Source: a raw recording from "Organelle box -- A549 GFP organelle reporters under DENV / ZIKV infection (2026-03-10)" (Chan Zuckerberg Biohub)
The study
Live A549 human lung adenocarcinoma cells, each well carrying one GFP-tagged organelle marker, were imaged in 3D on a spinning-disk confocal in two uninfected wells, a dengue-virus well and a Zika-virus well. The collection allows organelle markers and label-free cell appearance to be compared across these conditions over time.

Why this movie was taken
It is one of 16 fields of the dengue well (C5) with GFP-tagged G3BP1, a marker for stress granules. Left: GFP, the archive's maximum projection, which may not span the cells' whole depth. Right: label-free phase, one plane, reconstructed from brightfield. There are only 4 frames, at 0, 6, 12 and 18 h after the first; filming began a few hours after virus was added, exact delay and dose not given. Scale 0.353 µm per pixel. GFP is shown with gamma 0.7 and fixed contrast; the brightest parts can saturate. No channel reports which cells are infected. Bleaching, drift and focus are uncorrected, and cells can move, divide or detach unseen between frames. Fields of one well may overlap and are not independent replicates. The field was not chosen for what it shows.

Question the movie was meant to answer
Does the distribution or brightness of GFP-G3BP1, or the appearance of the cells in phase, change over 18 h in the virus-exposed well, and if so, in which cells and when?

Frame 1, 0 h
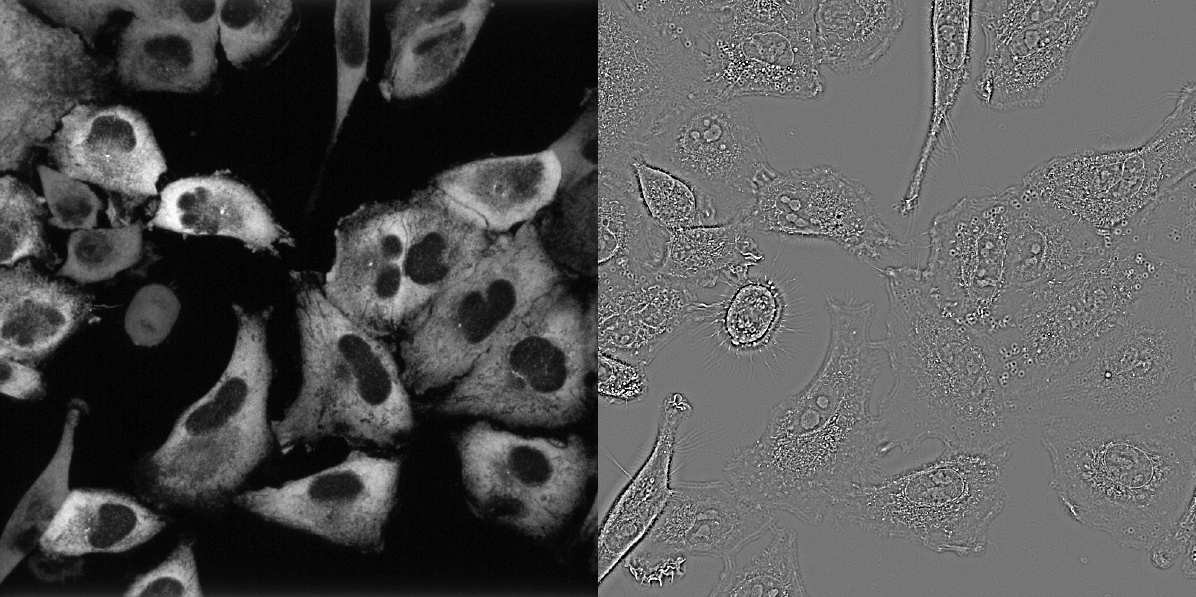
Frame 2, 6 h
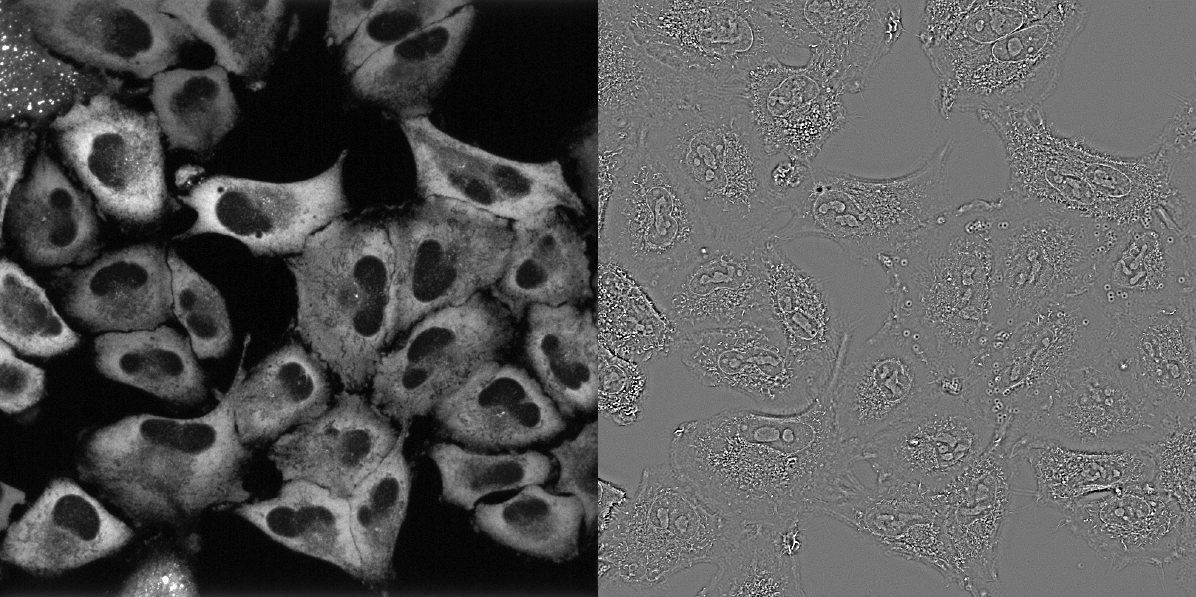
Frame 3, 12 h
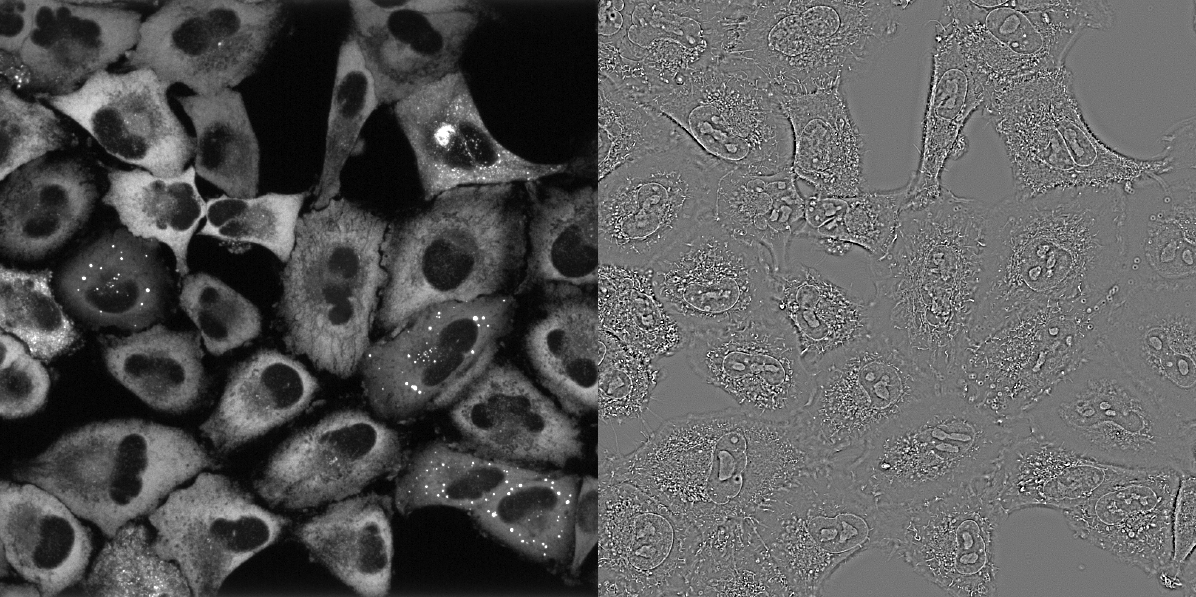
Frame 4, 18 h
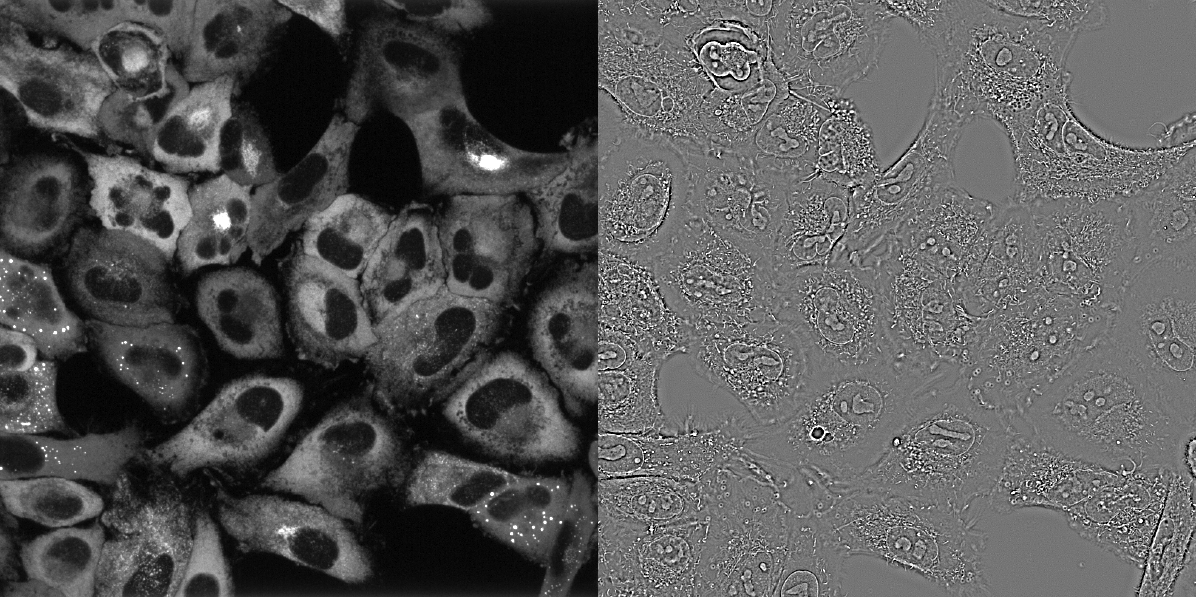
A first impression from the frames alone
Single large ragged G3BP1 masses build up beside nuclei as a second, late type of condensate. Seen: masses about 4-8 µm wide, usually one per cell, in cells that mostly lack round granules. They go from one cell at 12 h to at least five at 18 h and are absent from the uninfected fields compared. Known: flaviviruses replicate on perinuclear ER, and G3BP1 gathers with Zika dsRNA. Inference: these may be replication-associated G3BP1 or aggresome-like deposits at the centrosome, not enlarged stress granules. The ragged outline argues against a freely relaxing liquid droplet.

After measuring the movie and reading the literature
Stress-granule protein masses beside nuclei in dengue-exposed cells
In three fields of one dengue-exposed well, about 16 cells at 18 h had the stress-granule protein G3BP1 gathered in a patch roughly 5-9 micrometres wide beside the nucleus, which was not seen in two uninfected fields; whether the patch is anything other than clustered ordinary granules is untested.

What could not be tested comes first. Nothing marks infection, viral RNA or the centrosome, there is no untagged control, and only a maximum projection is given. The pixels can show where and when G3BP1 gathers, not why.

G3BP1 is normally spread through the cytoplasm and forms small round granules when translation is blocked. In this dengue-exposed field a second appearance is plain: a bright patch, mostly 5-9 µm wide, beside the nucleus or between nuclear lobes, in one cell at 12 h and five at 18 h. I leave out a sixth, a haze in a rounded cell.

The pattern repeats in 2 of 2 other dengue fields, all from one well, giving about 16 mass cells at 18 h, and was seen in 0 of 2 uninfected fields. At a contrast cut of 2.0 the dengue fields give 1 (false), 0, 3 and 16 hits over time and the uninfected fields 0 in eight frames. That cut was set after looking; control contrasts reach 1.93, and without a brightness rule early dengue hits appear too. The Zika field has packed granules at the same place, not compact masses.

The claim of a separate condensate type, in cells mostly without granules, suits this field but is weakened by the others. At least 3 of 4 DENV_8 mass cells also have granules, and several masses resolve into specks or a net. Of four cells followed from 12 to 18 h, two gain signal and two lose about 70%. Merging in projection and saturation could make packed granules look like one body, and a limited projection range could mimic fading. A ragged outline therefore says little about liquidity.

The place is organelle-rich in phase and resembles where flavivirus replication membranes converge (PMC10754076; PMC13288479). The nearest paper opened, PMC6613768, puts G3BP1 with Zika dsRNA in Huh7 cells. But in A549, G3BP1 was not enriched in West Nile or Zika replication organelles (PMC10830107). I give the replication-area reading about 40% and clustered ordinary granules about 35%.

Uninfected cells carry a tiny juxtanuclear speck, perhaps a seeding site or autofluorescence.

No source paper exists to report this. What remains new is narrow: live timing of a late juxtanuclear G3BP1 gathering in one dengue-exposed well. Deciding test: endogenous G3BP1 with dsRNA, NS3 and γ-tubulin, with cycloheximide, which should dissolve ordinary granules but not an aggresome.

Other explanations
1. Ordinary stress granules or RNase L bodies clustered near the centrosome and merged by projection and saturation (about 35%, nearly as likely as the chosen one). For: granules and mass in the same cell (at least 3 of 4 in DENV_8), specks resolved in several masses, ZIKV_10 clusters, fading in 2 of 4 followed cells. Against: a few masses look smooth in cells with few other granules (DENV_5 221,220; DENV_11 225,340), but these are the saturated ones, so smoothness is weak evidence.
2. Aggresome-like deposit (about 12%). For: one per cell, juxtanuclear, WNV/ZIKV aggresomes in A549. Against: 2 of 4 followed masses lose about 70% in 6 h, unless focus or projection range changed. For it in turn: the other 2 gained.
3. Viral-aggregated RNA condensate (about 5%). For: irregular G3BP1 assemblies with viral RNA are defined as VARCs. Against: for WNV/ZIKV in A549 genomic RNA was depleted from SGs without eIF4A inhibition.
4. Autofluorescence, cell thickening, rounding or dying (about 8% for the set; likely for DENV_5 135,61). Uninfected cells have a tiny bright juxtanuclear speck at all times, not tested for autofluorescence. Against: patches of several µm were not seen in the uninfected fields.
PROJECTION: a maximum projection can merge granules lying at different heights into one patch, and one that does not span the cell can make a mass seem to appear or fade. Gamma, 8-bit saturation and downscaling can make packed specks look smooth. They cannot easily explain the difference from uninfected fields processed alike, but they could produce the 'single compact body' look and the fading.

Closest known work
NEAREST: PMC6613768 (passages opened): ZIKV, Huh7, one day post infection, fixed; endogenous G3BP1 goes from diffuse to strong colocalisation with dsRNA and sediments with replication complexes. Differs: other virus, cell line, fixed; text does not describe one large mass; figures not seen.
PMC13288479 (passages opened): WNV/ZIKV in A549, replication vesicles at the MTOC with aggresome features; G3BP1 as SG marker in about 30% of WNV-infected cells. Same cell line, place and shape; passages read do not put G3BP1 in the patch; not dengue.
PMC10754076 (passages opened): live perinuclear replication compartments, also DENV; ER marker; movement independent of microtubules, unlike the aggresome account.
PMC10830107 (passages opened): A549, WNV/ZIKV; G3BP1 not enriched in replication organelles. Counter-result.
PMC4081823 (passages opened): DENV-2, Huh7; G3BP1 with sfRNA in cytoplasmic puncta, not a mass.
PMC11234502 (passages opened): review of SGs, RLBs, dRIFs and VARCs.
PMC5225315 (opened by find terms; only references came back).
PMC12282152 and PMC12968617 (not opened; abstracts only): SHFV recruits G3BP1 to replication sites; DENV/ZIKV vimentin cage.
LEFT AS NEW: live timing in tagged G3BP1 A549 cells of a dengue-exposed well, with gain in 2 and fading in 2 followed cells. Identity of the mass is not new knowledge, because it is untested.

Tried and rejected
Two brightness detectors flagged bright crescents in all movies and were dropped. The annulus detector misses the weak (199,115) and, at 12 h, the clear DENV_11 (225,340), and depends on a post hoc cut and brightness rule. Phase overlay found no distinct body at the masses. The DENV_5 mass cell could not be followed back to 6 h: that crop is almost empty background. Not done: whole-cell segmentation, counts per cell, granule scoring in every mass cell, the four unopened movies, separate z planes (not supplied).

